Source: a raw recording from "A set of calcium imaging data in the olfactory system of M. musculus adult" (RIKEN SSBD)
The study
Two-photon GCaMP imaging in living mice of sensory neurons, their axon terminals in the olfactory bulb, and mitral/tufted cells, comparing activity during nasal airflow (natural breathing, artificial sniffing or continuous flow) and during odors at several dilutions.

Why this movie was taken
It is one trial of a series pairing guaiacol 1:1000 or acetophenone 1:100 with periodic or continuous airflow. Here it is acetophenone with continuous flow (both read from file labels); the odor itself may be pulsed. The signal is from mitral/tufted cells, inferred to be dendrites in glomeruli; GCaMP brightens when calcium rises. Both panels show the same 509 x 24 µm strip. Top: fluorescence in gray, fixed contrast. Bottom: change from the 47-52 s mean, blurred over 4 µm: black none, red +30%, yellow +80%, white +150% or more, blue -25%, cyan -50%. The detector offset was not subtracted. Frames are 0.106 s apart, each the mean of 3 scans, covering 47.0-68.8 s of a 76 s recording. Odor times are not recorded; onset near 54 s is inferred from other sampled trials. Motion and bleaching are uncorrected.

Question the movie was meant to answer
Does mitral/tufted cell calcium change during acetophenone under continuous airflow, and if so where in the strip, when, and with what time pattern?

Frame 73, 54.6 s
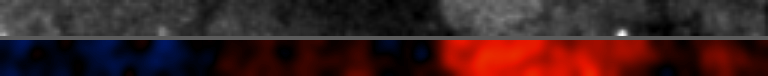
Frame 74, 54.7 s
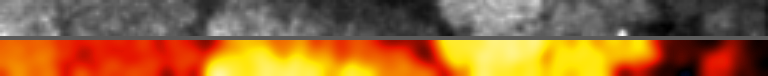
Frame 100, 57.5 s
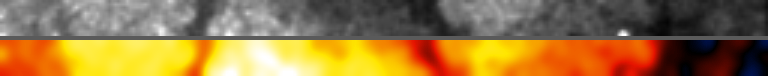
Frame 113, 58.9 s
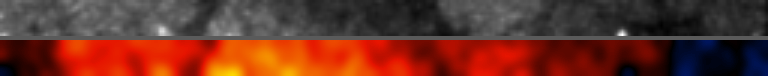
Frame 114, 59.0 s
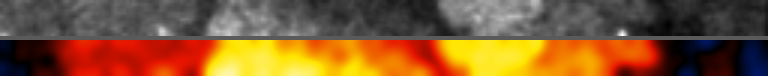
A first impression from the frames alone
Recruitment order changes within the odor train: the far-left tuft goes from ahead of the large tuft to last. At 54.7 s the far-left tuft is already above the large tuft (about +50% against +35%). By the eighth surge (59.0 s) the leaders beyond the gap have reached about +80% while the far-left tuft is still falling to baseline, and it peaks last, after the large tuft. Coarse sampling alone does not explain this, because the leaders are at similar levels in the two frames. A glomerulus's latency that depends on recent history would mean timing does not encode odor identity in a fixed way. Receptor adaptation or inhibition recruited by the leaders could delay the threshold crossing; both are inference.

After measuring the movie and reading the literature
One glomerulus slips from tied to last
In two of two recordings from a mouse's smell center, one odor-processing patch (a glomerulus) lit up together with its neighbor on the first acetophenone pulse but almost a tenth of a second after it from the third pulse on; it did not slip in the one recording with sniff-like airflow, and the cause is untested.

The cause of this effect is untested: no sensory-axon imaging, concentration series or matched amplitudes exist here, and guaiacol does not clearly show it (0 of 3 trials).

Mitral and tufted cells report odors partly through timing. The first reader thought that one far-left glomerular tuft changes its place in the order during a train of acetophenone pulses. In 2 of 2 trials with continuous airflow, it does. On the first pulse it rises with its large neighbour; whether it leads is not firm (-33 and -25 ms at half-rise; -21 to +13 ms at fixed thresholds). In the main movie it trails on 8 of 8 later timed pulses, by 63-106 ms, and peaks last; the second trial averages 88 +/- 22 ms. Other pairs of territories hold their lags. The second pulse cannot be timed. The lag is largest on pulses 3-4 and then partly relaxes.

Could the processing have made it? The movie is an excerpt of 3-scan means at fixed contrast. Simulated constant lags with those frames, slow calcium and the measured amplitudes stay constant. Saturated pixels were excluded, motion is negligible, and the part furthest from the neighbour shows the same or a larger lag. Averaging surges and then removing calcium decay keeps the change: to about 80 ms in both trials, with 95% ranges above 45 ms. So processing is unlikely for acetophenone-continuous. For guaiacol, residual calcium can account for the raw growth, and in the periodic guaiacol trial the corrected lag goes down.

In the one acetophenone-periodic trial there is no net slip (-4, then -1 +/- 18 ms), although pulse 3 is 36 ms late and the corrected lag drifts slightly the other way. Later surges are also larger there, so airflow and adaptation are confounded.

Adaptation is the simplest account: weaker drive crosses threshold later. Against it, guaiacol adapts this tuft as strongly without a delay that can be claimed after correction. Inhibition by earlier glomeruli was tested through the fall of the signal, which is no steeper mid-train than after the last pulse; that lends no support but is weak.

The nearest paper opened, Sirotin and colleagues (PMC4672005), shows smaller, later mitral/tufted responses by the seventh sniff. Left as new is a rank change between two tufts imaged together. The source paper could not be read and may plot it.

This is 1 tuft in 1 field, probably 1 mouse. It does not show that timing fails to encode odor identity; under sniff-like flow with acetophenone, this pair's order held on average.

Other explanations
1. Inhibition recruited by earlier glomeruli; 25%. Test run: far-left falls no faster mid-train, when leaders rise again, than after the last surge (drop at 200 ms 0.54 +/- 0.13 against 0.58 in 106; 0.56 +/- 0.11 against 0.56 in 105). This gives no support but is weak, since leaders rise only near the end of that window and inhibition could act on the rise.
2. Airflow signal: sniff-locked drive pins timing, so the slip appears under steady flow; 25% as a contributor. For: 107 against 105 and 106. Against: one periodic trial; amplitude differs too, so airflow and adaptation are confounded; guaiacol does not show it clearly.
3. Early fully adapting and late cell groups mixed in one tuft; 15%. No spatial split across columns; mixed dendrites not excluded.
4. First pulse differs in shape from later ones; 10%. Other territories keep nearly fixed relative lags.
5. Frame phase, motion, saturation, spill-over or residual calcium; under 5% for acetophenone-continuous, but residual calcium can explain the raw guaiacol growth, clearly so in 112.

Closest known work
Nearest opened: PMC4672005 (Sirotin 2015; passages read), awake mouse mitral/tufted spikes to repeated sniffs. Same: by the seventh sniff excitatory responses are smaller and later, like a lower concentration. Differs: median delays of about 4 to 24 ms in single units; no glomeruli imaged together, no rank change in the passages read, no airflow comparison. Left as new: a change of rank between two simultaneously imaged tufts, of about 110 ms, in 2 of 2 trials of one condition.
PMC8059884 (passages read): glutamate onto mitral/tufted dendrites; glomerulus-specific adaptation and facilitation over inhalations, but latency differences in awake mice reported as consistent across inhalations.
PMC6397952 (passages read): history dependence of responses to concentration change, not glomerular order.
Openings only: PMC5719977, PMC4585128, PMC8474650 (adaptation); PMC6597857, PMC6397951 (latencies). PMC7406285 (repeated sampling) not open.

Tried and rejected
Raw 28 Hz scans are not available, only 3-scan means; the 600 ms period against 106 ms frames samples three phases, so surges were fitted and phase-folded. Peak times are limited to whole frames and were not used for size. Windows letting the decay of surge 1 count as a peak gave false -200 to -466 ms values; windows requiring a trough first removed most, but the same failure returns in the raw averaged guaiacol-continuous bootstrap (-295 ms for 109; lower bound for 110), not used. Single-surge deconvolution was noisy (SD 39-54 ms in acetophenone-continuous), so surges were averaged first. The right-hand tuft seemed to move from late to early in 106 (213 to 11 ms), less in 105 (44 to -13); small, not claimed.

